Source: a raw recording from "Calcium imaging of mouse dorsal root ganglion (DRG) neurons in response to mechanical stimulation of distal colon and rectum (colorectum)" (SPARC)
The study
The authors image DRGs still connected to the colorectum ex vivo, in warm Krebs solution, to characterise how colorectal sensory neurons respond to mechanical and chemical stimuli and in which spinal-level ganglia they lie.

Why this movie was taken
It is one of many recordings made to survey responses ganglion by ganglion. It shows the L5 DRG of mouse 20201006 (saline group). VGLUT2 sensory neurons express GCaMP6f (brighter when calcium rises); widefield. Only a small share of a ganglion's neurons serve the colon. The file name gives the stimulus as colorectal distension (graded, steps from 15 to 60 mmHg); onset times are not recorded. Left: fluorescence as deposited, reduced in size. Right: same field, aligned, showing each spot's rise over baseline relative to its surroundings (black none, white 12%), lightly smoothed in space and time. The right panel hides field-wide changes; focus shifts, movement or debris can light it up, and rings or crescents when tissue shifts are probably dust. The 175 frames are one in 7 of 1225, so brief events can be missed. No time stamps; complete recordings of this series last about 30 to 35 s. Scale not recorded.

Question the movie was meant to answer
Do any neurons in this ganglion change calcium during colorectal distension, and if so which, when and how?

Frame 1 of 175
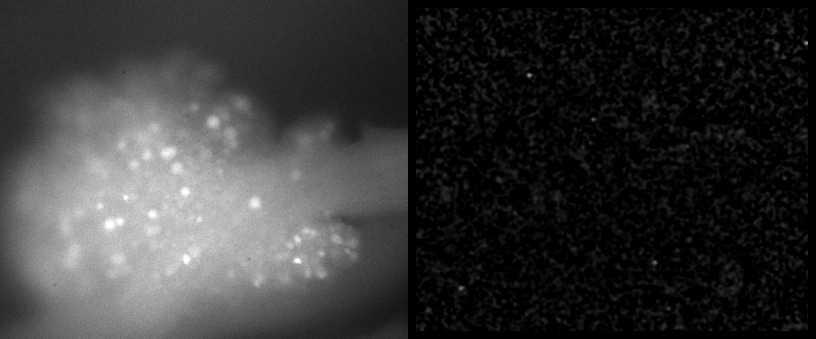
The L5 dorsal root ganglion holds the cell bodies of sensory neurons whose single axon splits, one branch running to the periphery and the other to the spinal cord. The VGLUT2 neurons here carry GCaMP6f, so a soma brightens when spikes invade it and open voltage-gated calcium channels, then dims over a second or so or longer as calcium is pumped out or stored. Stretching the colorectal wall should open mechanically gated channels in the endings of distension-sensitive afferents. In mice, colorectal afferents come mainly from lumbosacral (about L6–S1) and thoracolumbar ganglia, so L5 probably contributes few, and most somata here should serve skin, muscle or other targets.

At present the ganglion appears quiet: dozens of round somata stand out across its body and in a tight cluster beside the tapering nerve or root, yet the relative-change map holds only speckle, with no soma-sized rise. The brightest cells are therefore not necessarily firing; they may express more indicator, hold higher resting calcium, be stressed by dissection, or simply lie nearer the focal plane. The diffuse glow between them probably comes from out-of-focus somata and axons. Whether the colon is already being distended cannot be told from this frame.

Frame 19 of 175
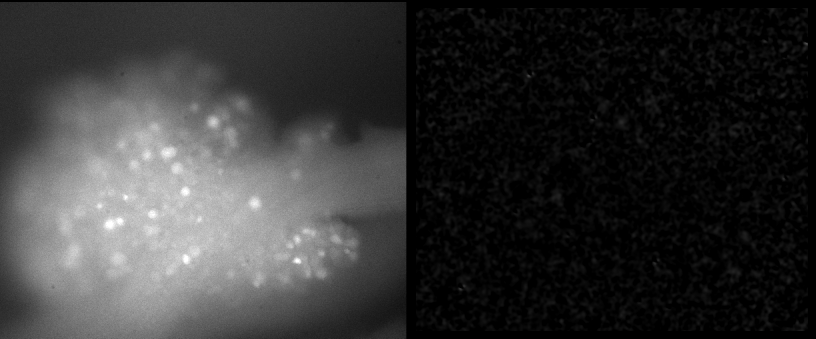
One L5 neuron fires briefly at the end of this stretch, shortly after the colon is probably first distended. Its soma in the ganglion body, hardly visible at rest, starts to brighten at frame 15, peaks at 17 about 7–8% above its resting brightness and has lost half of that rise by 19. The change map leaves this out because its reference for this cell lies above true rest. In similar recordings one spike adds 3% or more and clears in 1–2 s (PMC6513768), so a few spikes would be enough. The other somata, including the cluster beside the nerve, keep their brightness.

Between frames 8 and 11 the whole ganglion is displaced and then stays displaced, as if pulled steadily along its nerve; the pinpoints that change on the map then are dust left behind. The same shift comes at nearly the same sample in another recording of this ganglion and in an S1 distension recording, while a mucosal-flow recording has no such steps. It is therefore probably the first pressure step, although pressure itself is not recorded. The neuron begins about 1.2–1.6 s after the shift starts, so stretch could drive it with a delay, but one late transient could also be spontaneous.

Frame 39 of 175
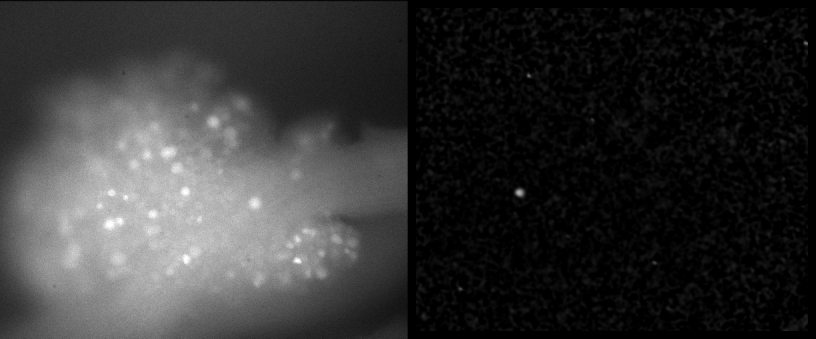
The neuron in the ganglion body now fires much harder while the ganglion stays displaced, probably during the first distension step. Its soma, still somewhat raised at frames 19–22, brightens sharply from 23, peaks at 31–32 about 17% above rest and falls by roughly a quarter by frame 39. At the usual recording length the climb takes about 1.6–2 s, longer than a single spike's transient would need, so repeated spikes are probably adding calcium faster than pumps and stores remove it. The compact, fixed soma brightens in the raw fluorescence too, so it is neither dust nor movement.

The ganglion springs most of the way back at frames 31–33, just as the soma starts to dim. Release of pressure could therefore have slowed the firing, although the signal is still well above rest at 39, some 1.2–1.6 s later, so discharge probably outlasts the step. The long delay before the main rise is unlike a neuron simply following the pressure, and spontaneous or injury-related discharge remains possible. Its neighbours and the cluster beside the nerve show no comparable rise, which fits sparse colonic innervation from L5.

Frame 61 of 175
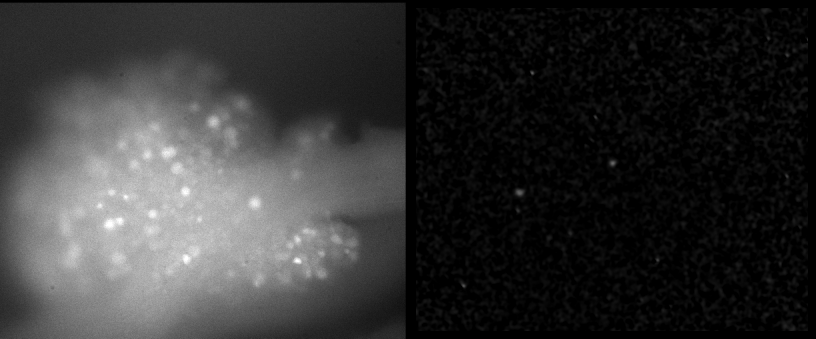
The active neuron keeps firing in bouts, now probably through a second distension step. The ganglion is displaced again from frame 40, slightly further than before, and stays so to 61. The soma dims until frame 43, brightens by 45, sags to about 49–51, recovers to a new peak at 54 and then falls through 58 to 61 while staying well above rest. Each rebound needs fresh calcium entry, so renewed spikes probably reloaded the soma before it had cleared the last load. Since its first transient at frame 15 the activity has lasted about 8–9 s at the usual recording length.

The first rebound follows the new displacement within about a second, which would suit stretch, but the later fall comes while the displacement is held. The cell could be adapting, following colonic contractions, or discharging on its own.

A second, smaller neuron in the mid-ganglion, toward the nerve, begins to respond about 3 s into the same hold. Its soma rises from frame 55–56 and reaches about 6–7% above rest by 57–60, small but clear in the raw fluorescence. Other somata, including the cluster beside the nerve, show no response.

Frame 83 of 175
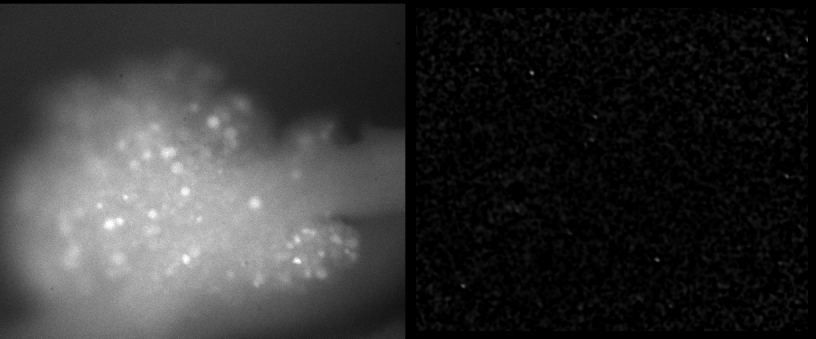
The main responder winds down and clears its calcium. Its soma fades gradually from frame 62, with a small rebound at 71–72, and is close to its original resting level by 79–83. The decline fits a time constant of roughly 2 s at the usual recording length, slow enough that occasional spikes may have continued before falling silent. The dark patch it leaves on the change map is not a calcium undershoot: in the raw fluorescence the soma never drops below the contrast it had at the start, so the map's reference for this cell is simply set too high.

The smaller neuron nearer the nerve peaks at 65–66, fades through 72–75 and is back at rest by 76, a single transient of about 3.5–4 s. Its peak comes as the ganglion relaxes (frames 65–66), and both cells are declining when a third, larger displacement begins at 72–73. This probable third pressure step produces no rise in either soma by frame 83, about 2 s later. That argues against either cell simply coding pressure, though a long delay, adaptation or contraction-driven firing could still link them to the colon. No other soma responds.

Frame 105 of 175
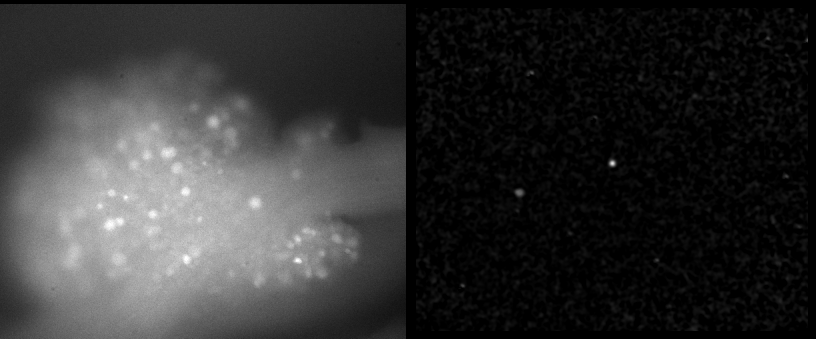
Both neurons start firing again late in the probable third distension step. The first responder, near rest at frames 83–87, jumps at 88–89, sags, jumps again at 94 and then climbs to 103–105, as expected if short bursts merge into steadier discharge. Its low phase was brief: it stood near rest only from about 79 to 87, some 1.5 s at the usual recording length. The change map shows this return only from about 101, because its reference for this cell lies above true rest.

The smaller soma rises from frame 90 and peaks at 100, then eases by 105. It is the same cell that responded around frames 55–75, since both signals sit at the same place, and its peak is now about twice as high. The build-up over some 2 s probably reflects repeated spikes adding calcium faster than it is cleared.

The ganglion had been displaced since frame 73, so both cells begin about 3 s into the hold, and both keep rising after it relaxes at 97–100. A slow or delayed effect of stretch, or a colonic contraction, could drive them together, but neither follows the step itself, and independent discharge remains possible. The other somata stay quiet.

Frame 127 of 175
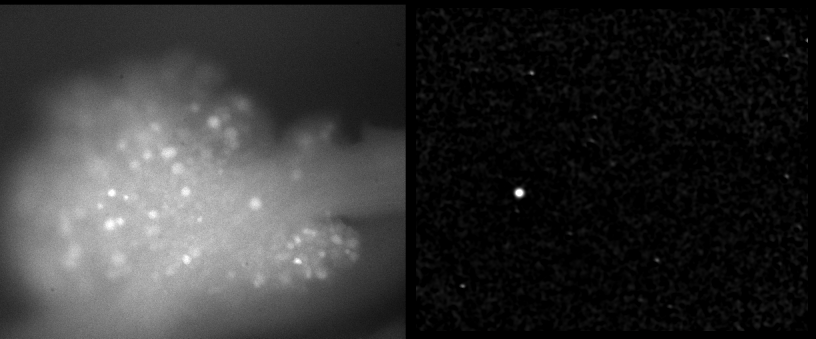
The two responding neurons now part ways during the largest displacement of the ganglion, probably the highest pressure step. The ganglion moves at frame 105 and stays displaced through 127. The first responder holds steady until 110, steps up at 111, creeps up to 118, steps up again at 119–121 and then levels off about 19% above its original rest. Fresh calcium entry must be outpacing clearance at each step, probably because its spike rate rose. The plateau is real: although the brightest core of the soma saturates, its unsaturated rim levels off as well.

The smaller soma has a last small bump at 108 and then fades, with little left by 127. That slow decline, with a time constant of about 3 s, suggests its firing tapered while calcium was cleared.

Opposite changes in two fixed somata rule out a focus shift as the common cause and weaken the idea of tightly shared drive. The main cell's rise begins about 1 s after the displacement and continues for 2 s more, which would suit an afferent excited by strong stretch, but it was already climbing before this step. The smaller cell loses its signal under the strongest stretch, so it is not a simple pressure coder. No other soma joins in.

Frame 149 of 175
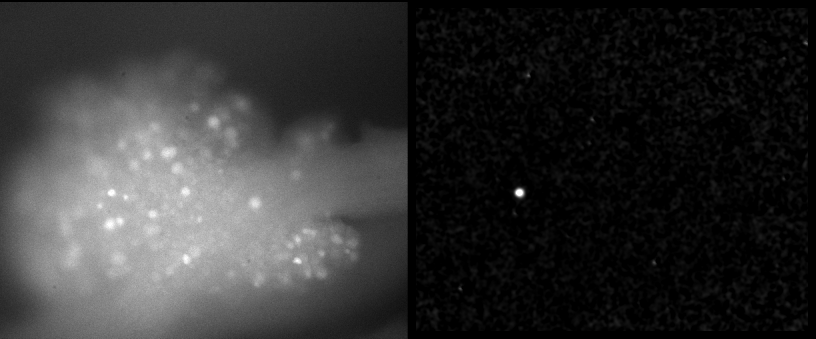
The first responding neuron keeps its calcium load high even though the colon has probably been released. The ganglion relaxes at frames 130–132, yet the soma holds the same plateau, about 19% above its original rest, from 127 to 149. Its earlier load faded with a time constant of about 2 s, so without new spikes most of the signal should have gone in the 3–4 s after release. Continued spiking is therefore probably reloading it.

A slowly adapting stretch afferent should quieten when pressure falls, and in an S1 recording of the same series neurons that follow the steps do dim after each one. Discharge that ignores the release points instead to after-discharge following strong stretch, to colonic contraction, or to tonic spontaneous or injury-related firing; without pressure or contraction records these cannot be separated.

The smaller cell returns to rest and stays there. No other soma joins, including the cluster beside the nerve, so the detectable response remains confined to two L5 neurons.

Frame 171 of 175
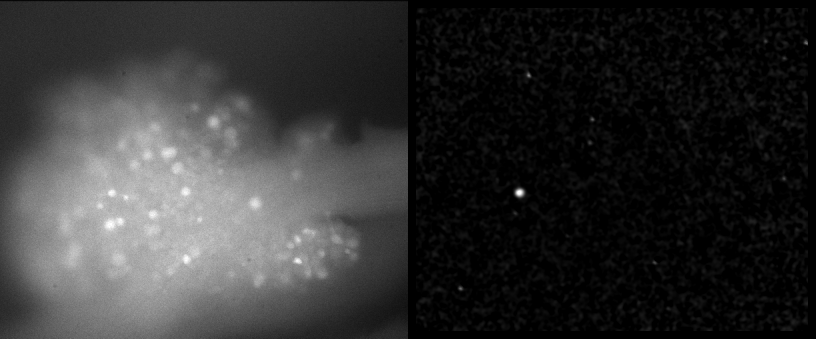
The first responding neuron stays strongly active but is now easing slowly. From about frame 152 its soma loses brightness steadily, and by 171 it has given up nearly a fifth of the rise it held on the plateau. Neighbouring somata keep their contrast to within about 3% over the same frames, so this is not a loss of focus; its spike rate has probably begun to fall. The decline is far slower than the roughly 2 s clearance seen earlier in this cell, so spikes probably still reload it, about 7–8 s after the probable pressure release at the usual recording length. Its calcium has been near its highest level for some 9–10 s.

The smaller cell stays at rest and no other soma joins in. Across the recording, then, one L5 neuron fired in bouts and then for a long spell, and one smaller neuron gave two transients. Two cells fit a sparse colonic supply, but the main neuron's bouts began late within the probable steps and its longest discharge outlasted them, so neither distension-driven nor spontaneous firing can be confirmed.

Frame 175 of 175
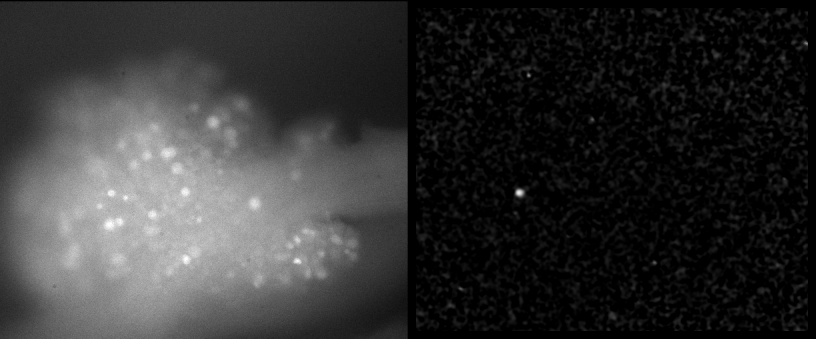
The first responding neuron is still carrying a raised calcium load when the recording ends, but it is on the way down. Its soma dims a little more in each sample from 171 to 175, continuing a slow decline while its neighbours stay steady, so its firing rate has probably dropped. Only the size of the last dip on the change map is exaggerated, because speckle rises across that whole sample. By 175 the cell keeps roughly 70% of its plateau rise.

At the usual recording length the high load has lasted about 9–11 s, and some 8–9 s of it follow the probable release of the last pressure step. An afferent driven only by stretch should have quietened well before now, so after-discharge, contraction or spontaneous and injury-related firing fit better, although none is shown. The recording stops before the cell returns to rest, so how the discharge ends is not seen.

The smaller cell and all other somata, including the cluster beside the nerve, show no response.

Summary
L5 sensory neurons carry spikes from peripheral endings toward the spinal cord. Spikes that invade the soma open calcium channels, so GCaMP6f brightens until pumps and stores clear the calcium. Times below assume a 30–35 s recording.

The ganglion itself is displaced four times, each time further, at about frames 8–31, 40–64, 73–96 and 105–129, and then stays partly relaxed. Each hold lasts about 4–5 s, close to the 5 s steps to 15, 30, 45 and 60 mmHg used in earlier work of this kind (PMC6513768). Other distension recordings of the series show steps at nearly the same samples, while a mucosal-flow recording does not. They probably mark the pressure steps, although pressure is not recorded.

All visible neurons were quiet for the first 2.5 s or so. One soma in the ganglion body, barely visible at rest, then gave a small transient (frames 15–19), rose sharply from frame 23, peaked at 31–32 and waxed and waned until about 61. It faded gradually to near rest by 79–87 (13–17 s), restarted at 88, climbed to a plateau by 121 (21–24 s), held it past the last step and eased slowly from about 152, still raised at the end.

A smaller soma nearer the nerve rose twice, modestly at frames 55–75 and more strongly at 90–127. No other soma, including the cluster beside the nerve, responded.

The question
The movie answers partly. Calcium clearly changed in two neurons: the main one in bouts (frames 15–75) and a long, high rise (from 88 to the end), the smaller one in two transients peaking at 65 and 100. Both signals are compact, fixed and present in the raw fluorescence, and they moved in opposite directions around frames 109–127, so tissue shift does not explain them.

Distension is not shown to be the cause. Set against the probable steps, neither neuron follows pressure. The main one starts about 1.5 s into the first step, is lowest during most of the third and stays at its peak for about 4 s after the fourth ends. The smaller one begins late in the second and third steps, peaks at or just after their release, and fades during the fourth. In an S1 recording of the series some neurons do rise and fall with each step, so locked responses can be seen when present. In earlier work only 7 of 791 colorectal afferents lay in L5, all high-threshold (PMC6513768), so activity during the lowest step is not what that class would predict. Delayed stretch effects, contraction and spontaneous firing cannot be separated, and brief, weak or out-of-focus responses could have been missed.

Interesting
1. The main responder changed from bouts to a long discharge that began during the third probable step and continued after the last was released. After-discharge following strong stretch, sensitisation, contraction, or ongoing spontaneous or injury-related firing could explain this. The timing is clear; its cause is not. Another recording of the same ganglion also has a soma firing out of step with the displacements, which favours ongoing discharge. Recorded pressure, repeated distensions and a no-stimulus control would test this.

2. The smaller cell twice began firing about 3 s into a hold and peaked near its release, the second time about twice as strongly, yet did not fire with the first or fourth step. It could be sensing slow wall contraction or relaxation, or be firing independently. I am confident it is the same cell, since both signals sit at the same place. Motility recording with repeated ramps and holds, plus retrograde tracing from the colon, would test this.

3. The two cells resumed within a fraction of a second of each other (frames 88 and 90), then diverged. A shared trigger such as a contraction could start both, with the smaller one adapting; chance is as likely from one coincidence, so confidence is low. Repeats, and block of colonic contractions, would decide.

